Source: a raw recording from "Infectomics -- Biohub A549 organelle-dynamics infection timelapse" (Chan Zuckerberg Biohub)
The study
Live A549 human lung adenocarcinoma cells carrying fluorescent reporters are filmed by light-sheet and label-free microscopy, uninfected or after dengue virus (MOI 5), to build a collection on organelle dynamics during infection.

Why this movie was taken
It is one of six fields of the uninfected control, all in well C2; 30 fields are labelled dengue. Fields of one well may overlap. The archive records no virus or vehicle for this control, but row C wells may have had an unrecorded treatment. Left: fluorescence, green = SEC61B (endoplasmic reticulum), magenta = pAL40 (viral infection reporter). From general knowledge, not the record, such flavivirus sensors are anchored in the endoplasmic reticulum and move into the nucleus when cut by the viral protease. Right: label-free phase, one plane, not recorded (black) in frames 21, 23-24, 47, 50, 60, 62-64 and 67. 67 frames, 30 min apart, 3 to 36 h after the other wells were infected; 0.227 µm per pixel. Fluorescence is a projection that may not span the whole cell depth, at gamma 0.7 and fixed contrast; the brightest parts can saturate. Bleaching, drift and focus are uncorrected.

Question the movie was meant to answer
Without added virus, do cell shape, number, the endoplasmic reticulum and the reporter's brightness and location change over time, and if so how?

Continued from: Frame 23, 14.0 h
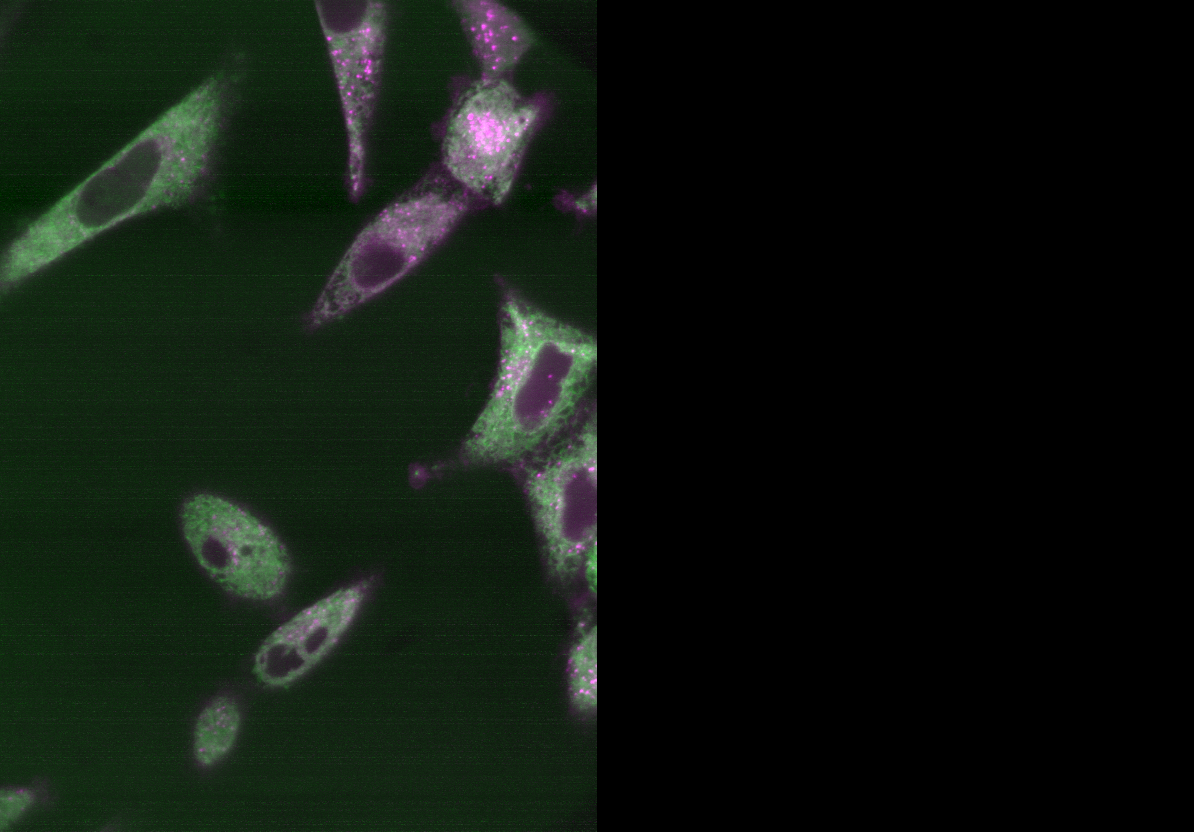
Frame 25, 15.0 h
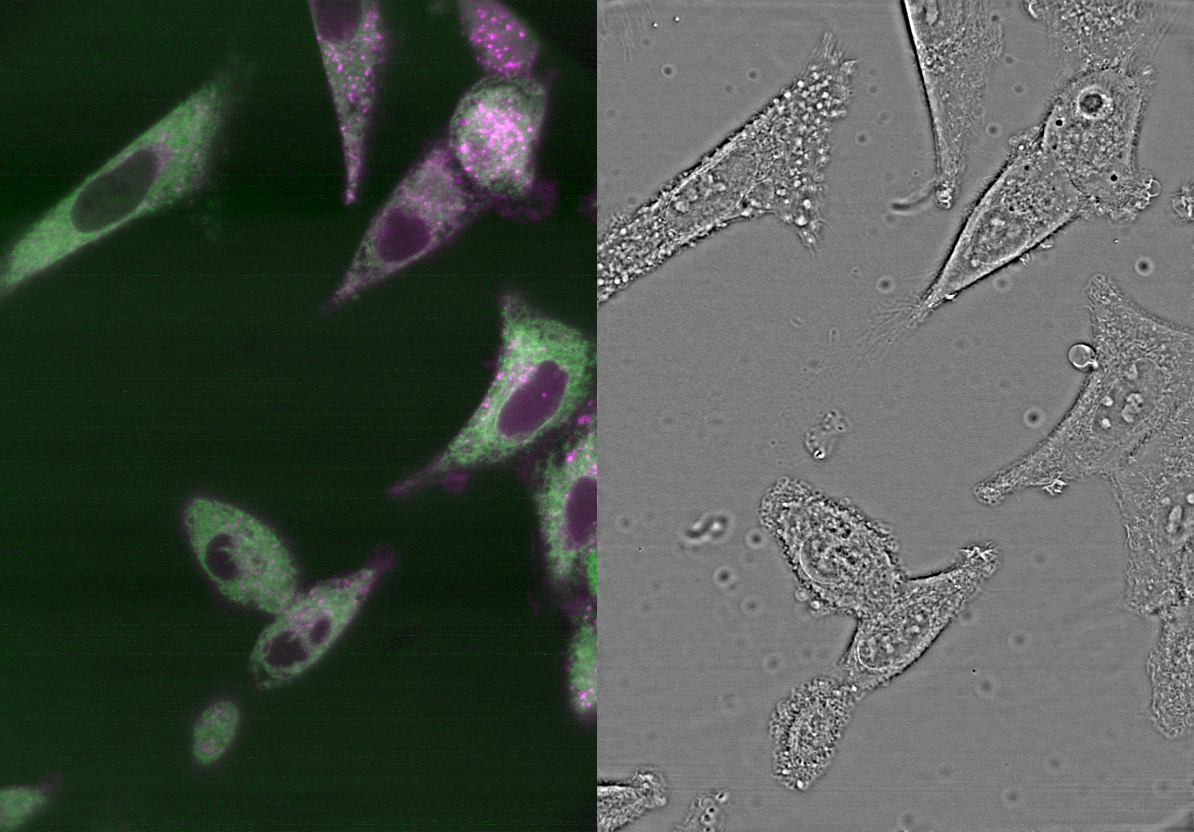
The broad cell at right is building a new arm. The thin process seen at 14.0 h has become a tapering extension, with ER filling its base and pAL40-rich, SEC61B-poor ruffles at its tip and side. This favours true outgrowth over refilling of a retraction fibre, with ER probably following an actin-driven front.

The migrating cell shifts its nucleus forward and withdraws its tail, leaving retraction fibres in phase. Its front now abuts the upper-right neighbour, whose ER-rich body has rounded again while a ruffle spreads at its lower right. That cell's puncta are less centrally packed, and its nucleus remains hidden.

The compact cell's ER-free compartment is obscured at 14.5 h, then returns larger and crescent-shaped, with SEC61B-bearing folds entering it. This supports a folded or lobed nucleus, variably hidden by ER. It has also met the upper daughter, which extends a ruffled tip and still touches its sister in phase. Nuclear pAL40 does not clearly rise.

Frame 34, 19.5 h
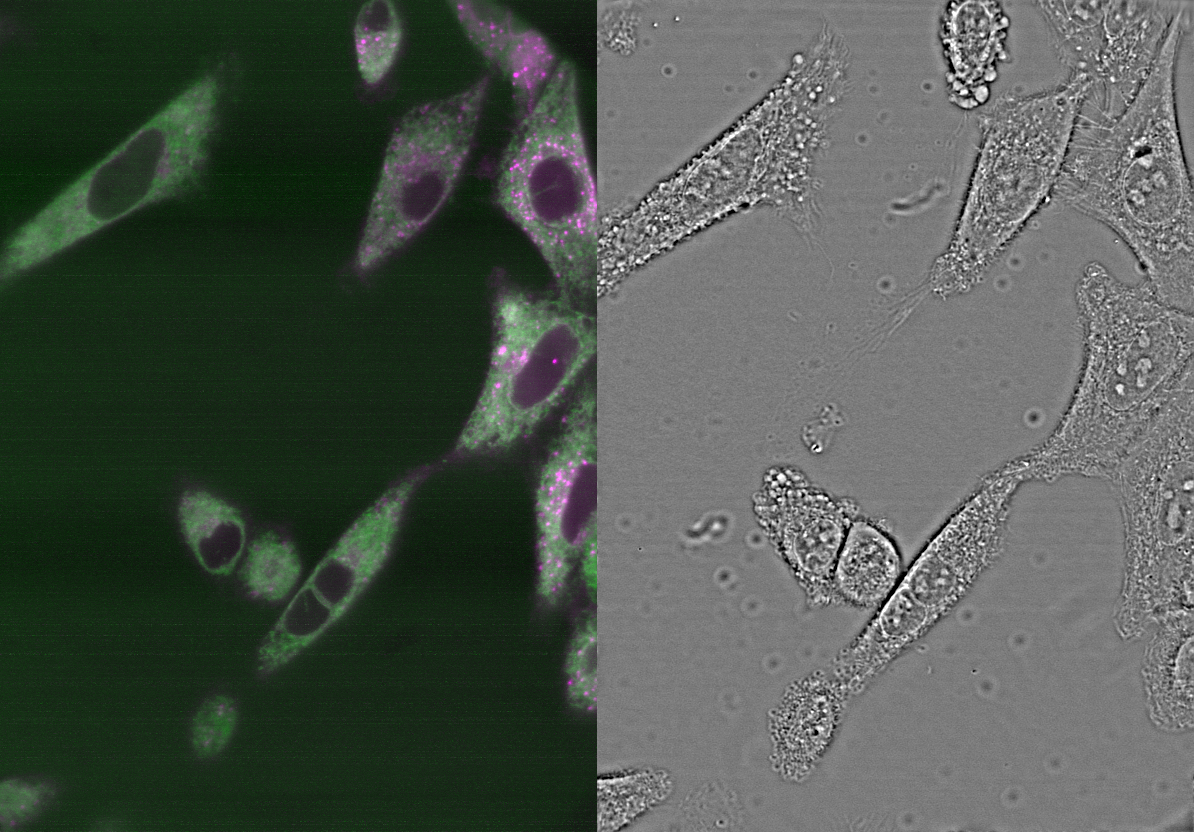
A third division adds to the evidence for cycling: the compact cell smooths by 16.5 h, is spherical on short retraction fibres at 17.0 h, and has become two cells by 18.0 h. Its long-lived lobed nucleus therefore did not block mitosis. One daughter already has a clear, notched nucleus; the other's is obscured. The tapered cell at the top edge also rounds by 18.0 h, then reappears smaller and blebbing; division is probable, but no sister is identifiable.

The upper-right neighbour elongates and flattens, exposing a SEC61B-creased nucleus as puncta spread around it. Its nuclear pAL40 is newly visible, with no evidence of reporter cleavage. The migrating cell retracts its tail, becomes squarish, then rebuilds a point by 19.0 h.

The broad cell's arm meets the elongating upper daughter from the second division, joined through a thin, SEC61B-poor neck. That daughter's nucleus is now split by a sharp membrane septum. The broad cell's punctum travels with its nucleus and stands out more than twice as strongly as at 14 h, while the diffuse nuclear pAL40 around it does not rise. No extra SEC61B is resolved at it, so reporter collecting at a spot inside the nucleus fits at least as well as an envelope fold.

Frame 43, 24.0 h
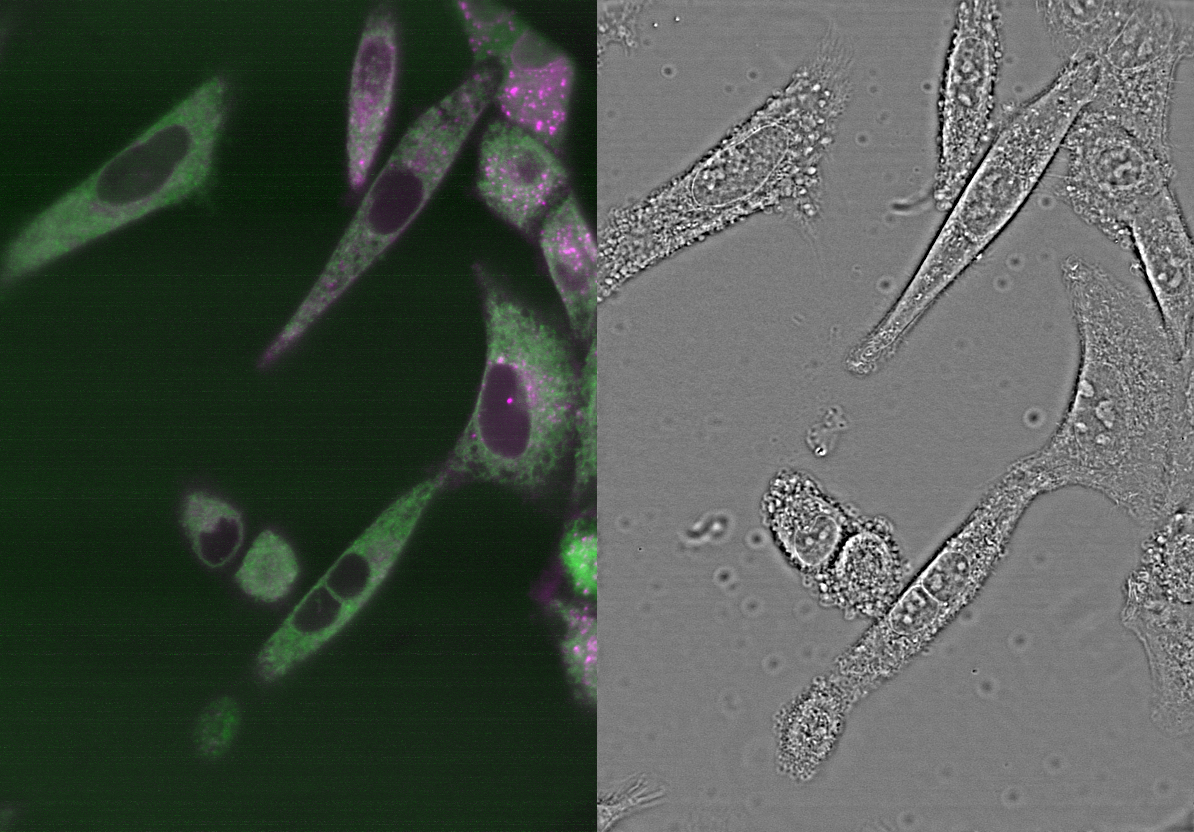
A fourth division adds to the evidence for cycling: the upper-right neighbour's creased nucleus is indented by ER and pAL40 puncta at 20.0 h, and by 20.5 h the cell is a sphere in which bright puncta surround a small ER-poor centre, probably the chromosomes. Two round daughters are separate by 21.0 h. Its 13.5 h contraction was therefore distinct from this mitosis. Puncta are sparse in the daughters at 21.0 h and prominent again by 21.5 h; dispersal or position outside the projection could explain that brief gap. The daughters flatten and show ER-poor nuclear areas by 22.0 h.

The formerly blebbing top cell smooths and elongates, arguing against irreversible injury and fitting post-mitotic recovery. The migrating cell extends its pAL40-tipped process until about 22.0 h, with ER filling it behind. The broad cell's nucleus turns and, after indentation by a punctate ER mass, becomes oval; its bright punctum turns with it, supporting a nuclear or envelope location.

The compact cell's daughters stay compact and become vesicle-edged again, and the split nucleus persists beside them. A cell at the right edge rounds near 23 h, perhaps mitotically. Diffuse nuclear pAL40 shows no convincing rise.

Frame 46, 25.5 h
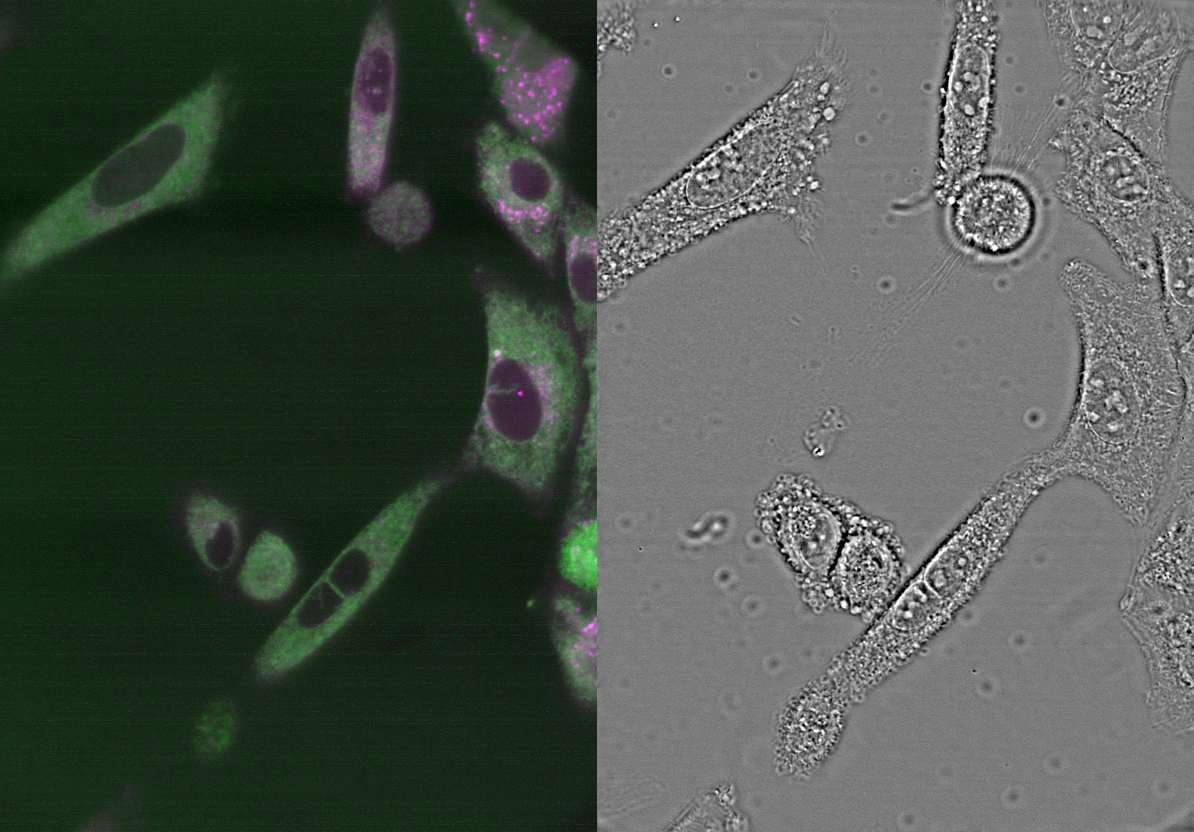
The migrating cell has abandoned its front–rear polarity and rounded up, most likely entering mitosis. At 24.5 h ER and puncta press into the edge of its nucleus. By 25.0 h both ends have pulled in and the nuclear outline is nearly lost, and by 25.5 h it is a smooth sphere holding long retraction fibres on both sides. Cortical actomyosin tension and loosened adhesion probably drive this. SEC61B and pAL40 look even across the sphere. Puncta are no longer distinct, unlike the fourth division's rounded mother at 20.5 h, where they ringed an ER-poor centre; stage, or the depth sampled in a taller cell, could account for the difference. No chromosome area or sister is visible yet.

In the broad cell, a SEC61B-bearing fold crosses the nucleus from 25.0 h and ends near the punctum by 25.5 h. The punctum was there for many hours without a resolved fold and still shows no extra SEC61B, so a fold meeting an existing body is as likely as one that formed it. The fourth division's daughters now have clearer nuclei, with puncta gathered to one side in the upper one, fitting early-interphase reassembly. pAL40 looks spotted in the top cell's nucleus, perhaps at nucleoli, but no convincing diffuse nuclear rise appears.

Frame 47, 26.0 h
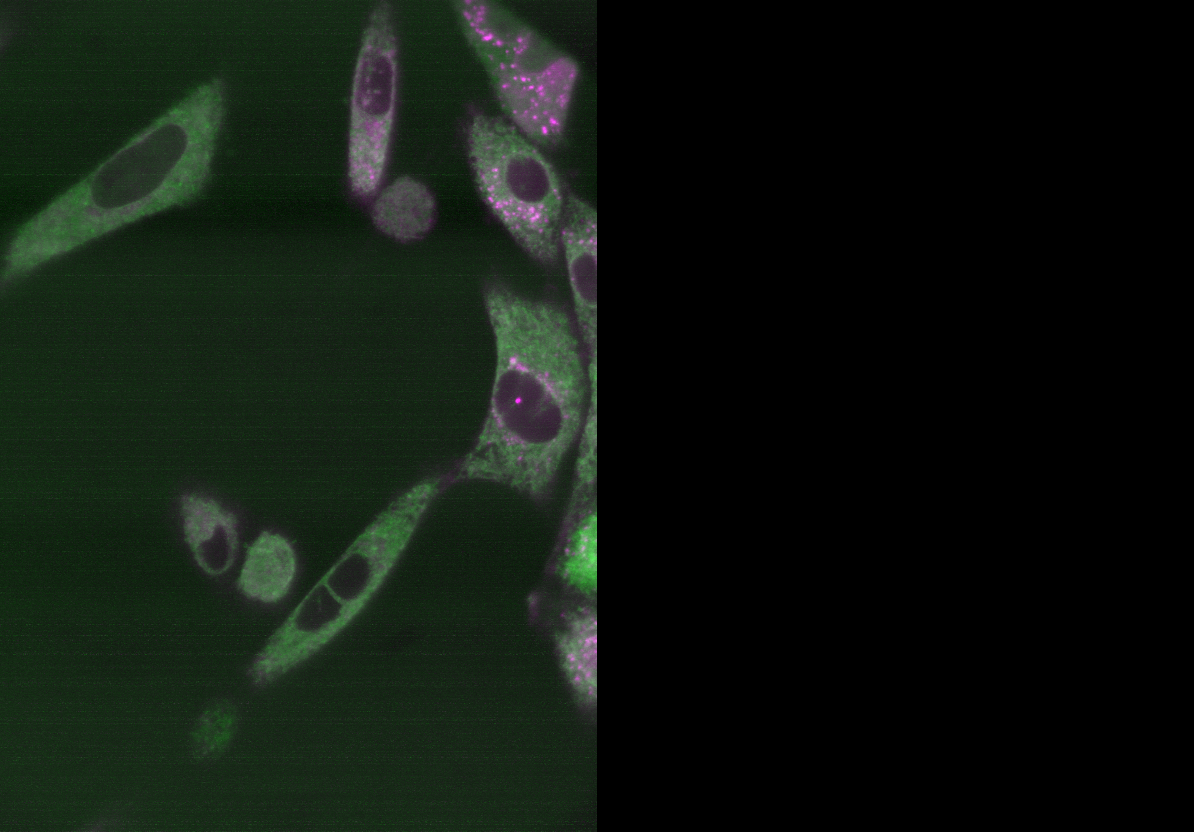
The rounded cell is still held in its spherical state, which supports mitosis over a passing contraction but doesn't prove it. It has neither respread nor cleaved, no nuclear envelope or chromosome area is resolved, and SEC61B and pAL40 remain mixed throughout; the strand-like ER texture of 25.5 h looks finer. Without phase, its retraction fibres can't be checked.

In the broad cell, the SEC61B-bearing fold is much less distinct, while the nucleus has become broader and more angular and its punctum remains inside the outline. The fold may have flattened or left the sharply imaged depth, so the punctum does not depend on a visible fold. The split nucleus below keeps its septum, and the compact daughter keeps its notch.

In the puncta-rich cell at the upper right, a smooth pAL40-rich, SEC61B-poor area lies beside an oval, envelope-rimmed nucleus that holds less pAL40. The area was already there at 25.0 h, so it is probably thick cytoplasm rather than a nuclear rise. No other nucleus clearly gains diffuse pAL40.

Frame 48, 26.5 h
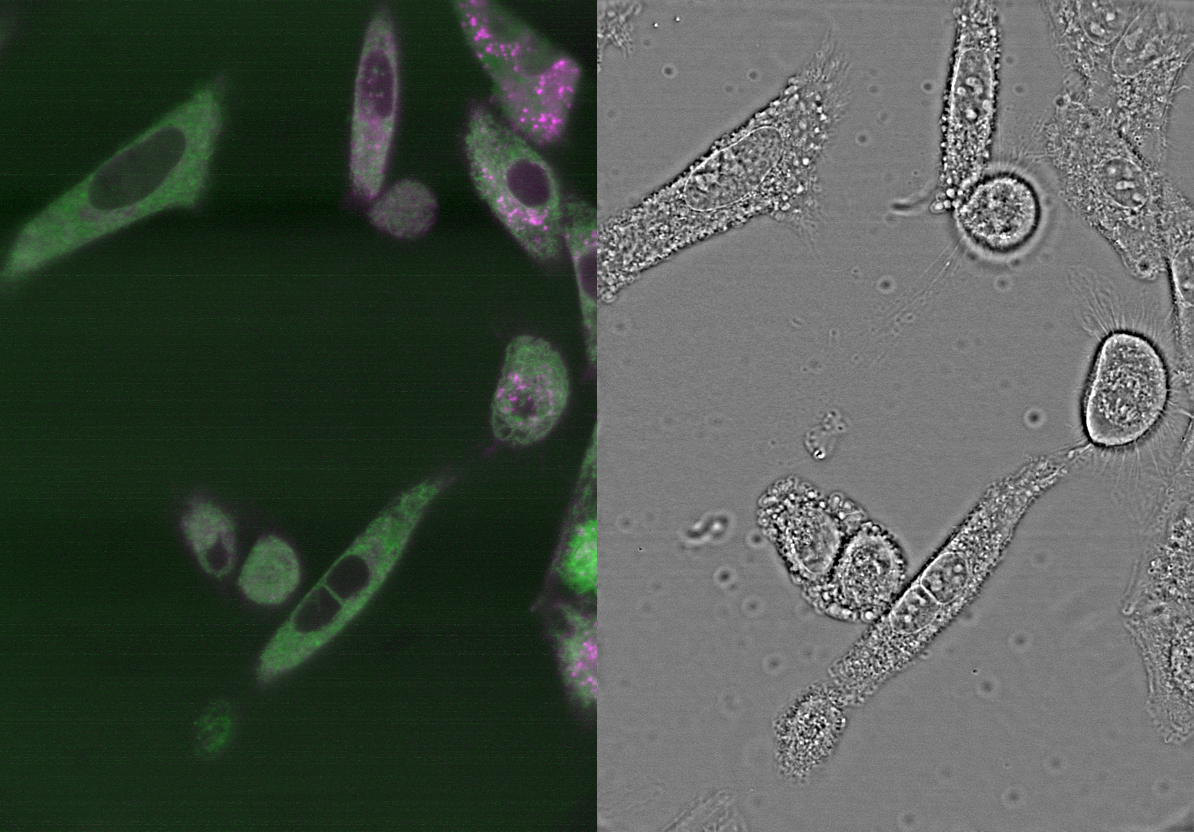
The broad cell has rounded up within 30 minutes, probably entering mitosis: it has pulled in its corners and become a smooth, thick ovoid on a fringe of retraction fibres, still tethered to the elongated daughter by a thin, SEC61B-poor neck. Its large nuclear outline is gone. pAL40 puncta ring a small, irregular ER-poor centre, resembling the first and fourth divisions and perhaps marking condensed chromosomes after envelope breakdown, while SEC61B membrane is packed into curved layers toward the cortex. The nuclear punctum can't be told from the others, as expected if envelope breakdown had released an intranuclear body or dismantled a fold. No chromosome plate or cleavage is visible.

The migrating cell remains spherical, and phase confirms its retraction fibres, but division is still unproven. The split nucleus shows its septum in phase too, with nucleoli on both sides, fitting deep lobulation or two nuclei. The pAL40-rich area at upper right stays beside that cell's nucleus, again arguing against a nuclear rise; no other nucleus clearly gains pAL40.

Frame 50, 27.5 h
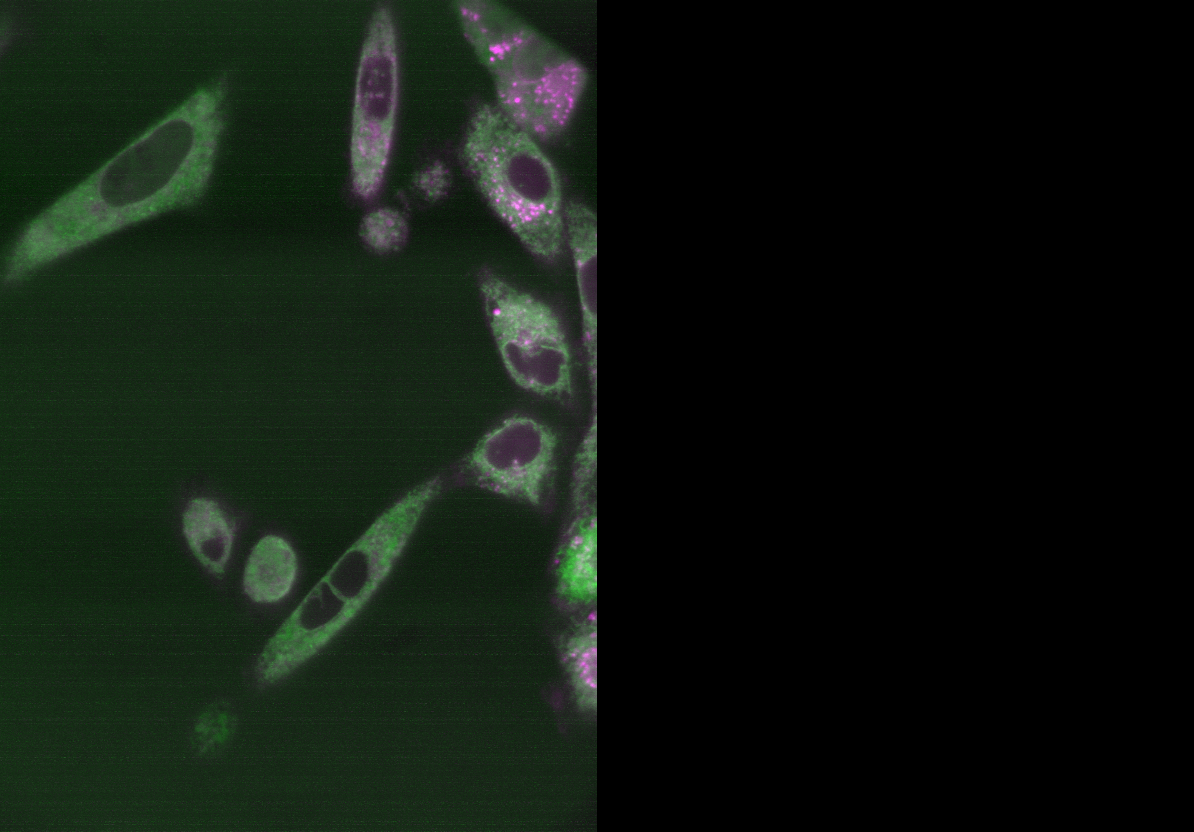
Both rounded cells have divided, confirming the suspected mitoses and bringing the clearly resolved divisions in this uninfected field to six. The broad cell is itself the upper daughter of the first division, so its complete cycle took about 22.5 h, from the separation seen at 4.5 h to this one at 27.0 h. A roughly day-long cycle is usual for A549 cells, so growth was not obviously slowed in this lineage. It also moves fastest through division: the ovoid of 26.5 h is two spreading daughters by 27.0 h, each already with a SEC61B-lined nucleus, so chromosome separation, cleavage and much of envelope reassembly fit within about 30 minutes. pAL40 puncta mark their facing edges at 27.0 h, probably near the cleavage site, and are gone from there by 27.5 h. The upper nucleus is deeply notched beside punctate ER, perhaps from uneven envelope closure. The lower daughter keeps the mother's link to the elongated cell. Moderate pAL40 fills both nuclei, again consistent with re-import of a soluble pool rather than cleavage by viral protease.

The migrating cell's daughters are separate by 27.0 h but stay small and round, with no resolved nuclei. Their signal turns granular by 27.5 h, suggesting puncta and ER are beginning to reorganise. No interphase nucleus clearly gains pAL40.

